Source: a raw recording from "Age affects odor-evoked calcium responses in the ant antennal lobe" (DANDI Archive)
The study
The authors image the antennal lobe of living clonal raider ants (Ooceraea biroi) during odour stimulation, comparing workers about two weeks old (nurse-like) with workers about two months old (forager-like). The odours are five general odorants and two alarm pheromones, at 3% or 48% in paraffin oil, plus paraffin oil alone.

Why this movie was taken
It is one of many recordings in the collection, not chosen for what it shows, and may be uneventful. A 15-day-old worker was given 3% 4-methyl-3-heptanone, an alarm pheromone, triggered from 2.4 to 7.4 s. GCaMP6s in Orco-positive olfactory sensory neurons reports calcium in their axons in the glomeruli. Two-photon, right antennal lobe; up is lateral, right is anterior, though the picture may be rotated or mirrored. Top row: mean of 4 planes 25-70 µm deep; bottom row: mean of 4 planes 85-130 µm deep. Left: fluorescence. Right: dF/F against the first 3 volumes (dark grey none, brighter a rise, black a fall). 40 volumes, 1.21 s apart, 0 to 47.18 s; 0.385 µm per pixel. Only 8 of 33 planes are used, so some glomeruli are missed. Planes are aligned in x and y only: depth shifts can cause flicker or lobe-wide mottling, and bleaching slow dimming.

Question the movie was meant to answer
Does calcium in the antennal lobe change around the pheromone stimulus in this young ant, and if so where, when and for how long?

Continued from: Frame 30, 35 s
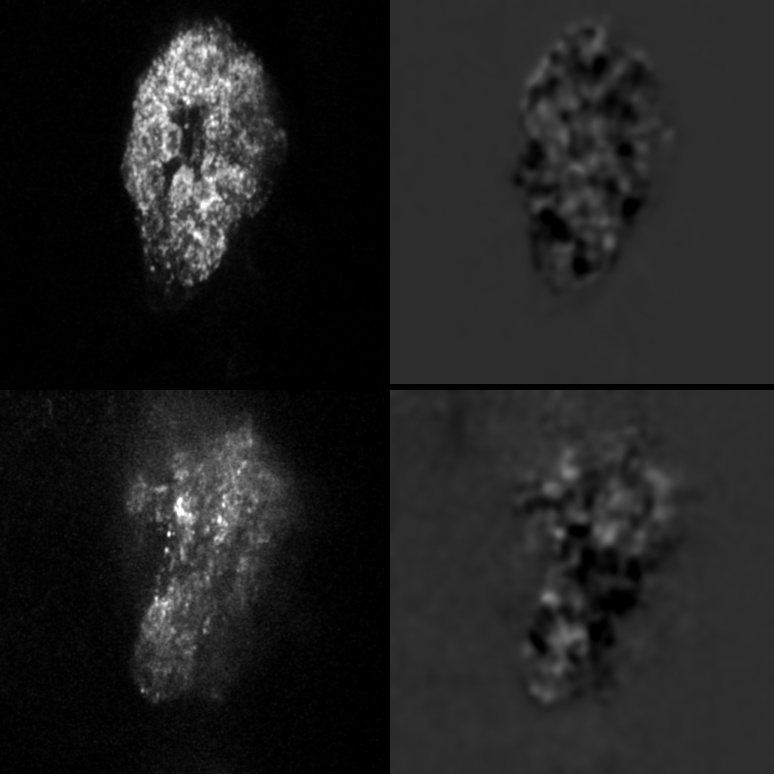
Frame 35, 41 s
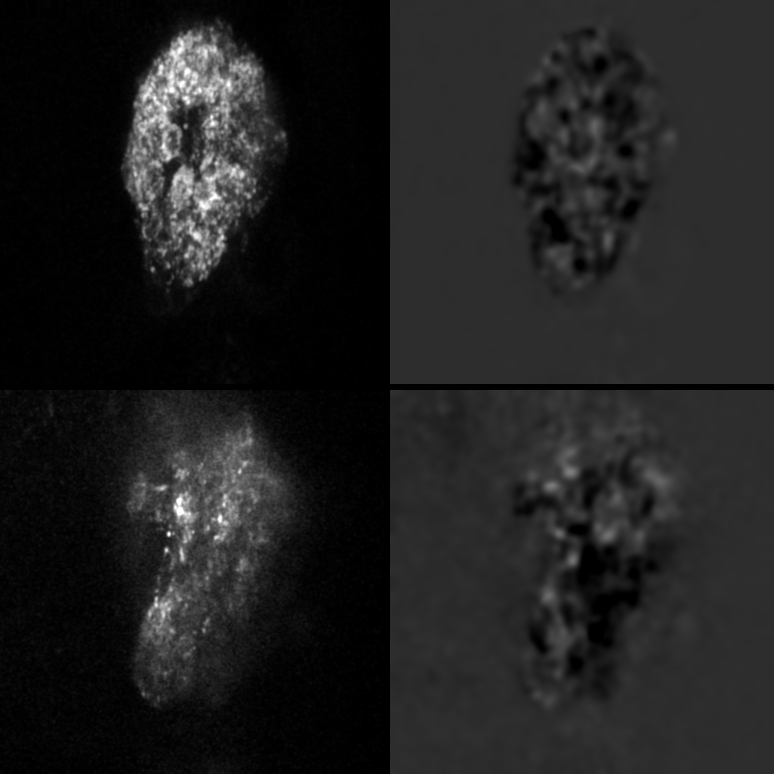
The medial patch's axons show no pheromone-evoked calcium that can still be seen about 34 s after the trigger ended: the patch's centre is now somewhat below its pre-odour signal. The faint streak lateral to it, at the site of its small former neighbour, weakens gradually from 35 to 41 s to about half its rise. Residual calcium clearing from those terminals could contribute, but the medial tip fades too, and new dark gaps open as the dark anterior mesh thickens and spreads medially. The fine structure of the medial end otherwise changes little, so the lobe is still near the same shifted depth, with at most a small further drift.

Bleaching could add to the deep loss, but it should dim neighbouring axons smoothly, whereas lateral bright spots persist beside the dark mesh. The shallow mottling also sharpens somewhat from 39 s, with no glomerulus filling, as expected if the tissue moves rather than if another receptor type starts responding.

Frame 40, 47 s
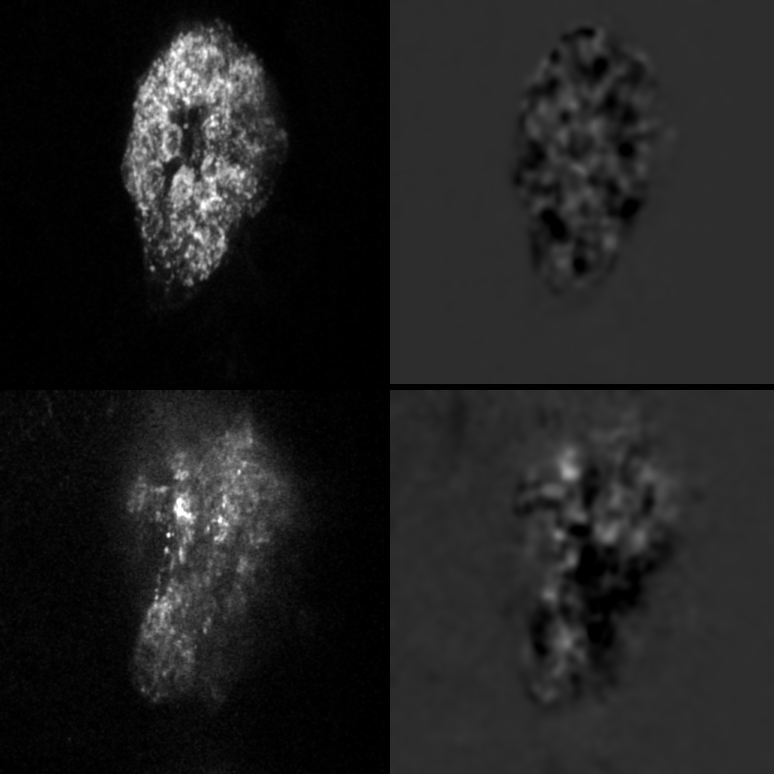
The deep lobe's sensory axons end the recording with no new calcium event that can be separated from movement. The dark anterior mesh barely changes from 41 to 46 s. At 47 s a lateral spot near the brightest axon puncta brightens within one volume, while the faint spot between the medial patch and its former neighbour also brightens slightly. Their joint rise, with the dark hollow still present, favours a small depth shift. Spontaneous firing at the lateral spot remains possible, but no later volume can test it. The shallow mottling stays fixed.

Overall, this young ant probably answered the pheromone in at least one medial deep glomerulus. Calcium rose about 1 to 2.4 s after the trigger, peaked at 6 s, fell to about half its peak rise by 14 to 16 s and, at a matched tissue depth, no longer exceeded the surroundings at 25 s. An anterior neighbour probably responded too, but movement hid its course. A second pheromone trial in this ant fills patches at roughly corresponding sites and a propionic acid trial does not, which favours a response to the pheromone; the ant's own paraffin-oil control is still missing, and unsampled glomeruli may also have responded.

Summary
Orco-positive olfactory neurons carry odour information from the antenna into antennal lobe glomeruli. When odorant receptors open, the neurons spike, calcium enters their axon terminals and GCaMP6s brightens. From 0 to 2.4 s the lobe showed only weak, movement-like flicker. At 4 s a cluster near the nominally medial end of the deep lobe had risen by about 50%, and by 5 s one glomerulus-sized patch had become bright there. A second patch on its anterior side was as bright at 5 to 6 s but sank at 7 s, probably because a depth shift moved it out of the sampled planes; it is a likely second responder whose time course is lost.

The main patch peaked at 6 s, near 2.8 times its pre-odour fluorescence, and then declined slowly: about 2.3 times at 8 s, twice at 10 to 13 s, 1.9 times at 16 s and 1.6 times at 21 s. Its neurons probably kept firing ever more weakly while pheromone cleared. The deep lobe shifted at about 10 s, then switched between two depths at 22, 25 and 29 to 30 s. At 25 s, when it was back at its 21 s depth, the patch no longer exceeded its surroundings. The lobe had not returned to its baseline depth by 47 s. No sampled shallow glomerulus filled convincingly.

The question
The movie answers this with fair confidence for one site. Calcium rose in sensory axons of at least one medial deep glomerulus, beginning between 2.4 and 5 s, peaking at 6 s and falling to about half its peak rise by 14 to 16 s. The 5 to 8 s volumes are the best evidence, especially 6 and 8 s, when the shallow lobe was nearly flat yet the patch stayed raised. The local signal probably ended between 21 and 25 s, because two volumes at matched depth show it disappear. The exact onset is uncertain because movement accompanies it at 4 s.

In another trial of the same pheromone in this ant, medial, anterior and tip patches fill at roughly corresponding sites from about 5 to 6 s, while 3% propionic acid raises nothing there through 9 s. Airflow or mechanical stimulation alone is therefore unlikely. There is no paraffin-oil trial for this ant here, and an older ant given paraffin oil alone showed only movement-like changes. Two other young ants given this pheromone showed at most weak or brief deep rises, so how general the response is remains open. Unsampled planes may hide more responders.

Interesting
1. The patch's signal outlasts the trigger by more than 13 s, declining rather than holding steady. This could mean slow odour clearance, prolonged receptor activation or weak presynaptic inhibition, which might help sustain alarm. I am fairly sure that it persists, because the repeat trial also decays slowly, and unsure why. Photoionisation measurements of odour at the antenna and GABA-receptor blockers would separate these.

2. The anterior patch and the medial tip may be separate responding glomeruli. In the repeat trial both fill as distinct patches, and the anterior one comes and goes between volumes, as if movement carries it across the sampled planes. The small spot beside the main patch could be a neighbour or part of the same glomerulus. My confidence is moderate for the first two and low for the spot. Analysing all 33 planes with depth correction, and matching them to an antennal lobe atlas across ants, would decide.

3. The lobe's depth shifts increase after the odour and end by switching between two positions. The ant may be moving its antennae or muscles in alarm, but growing shifts also appear in the propionic acid and paraffin-oil recordings and some flicker preceded the odour, so slow mechanical drift is at least as plausible. My confidence is low. Filming the antennae and adding a calcium-insensitive fluorophore, with paraffin-oil controls, would test this.

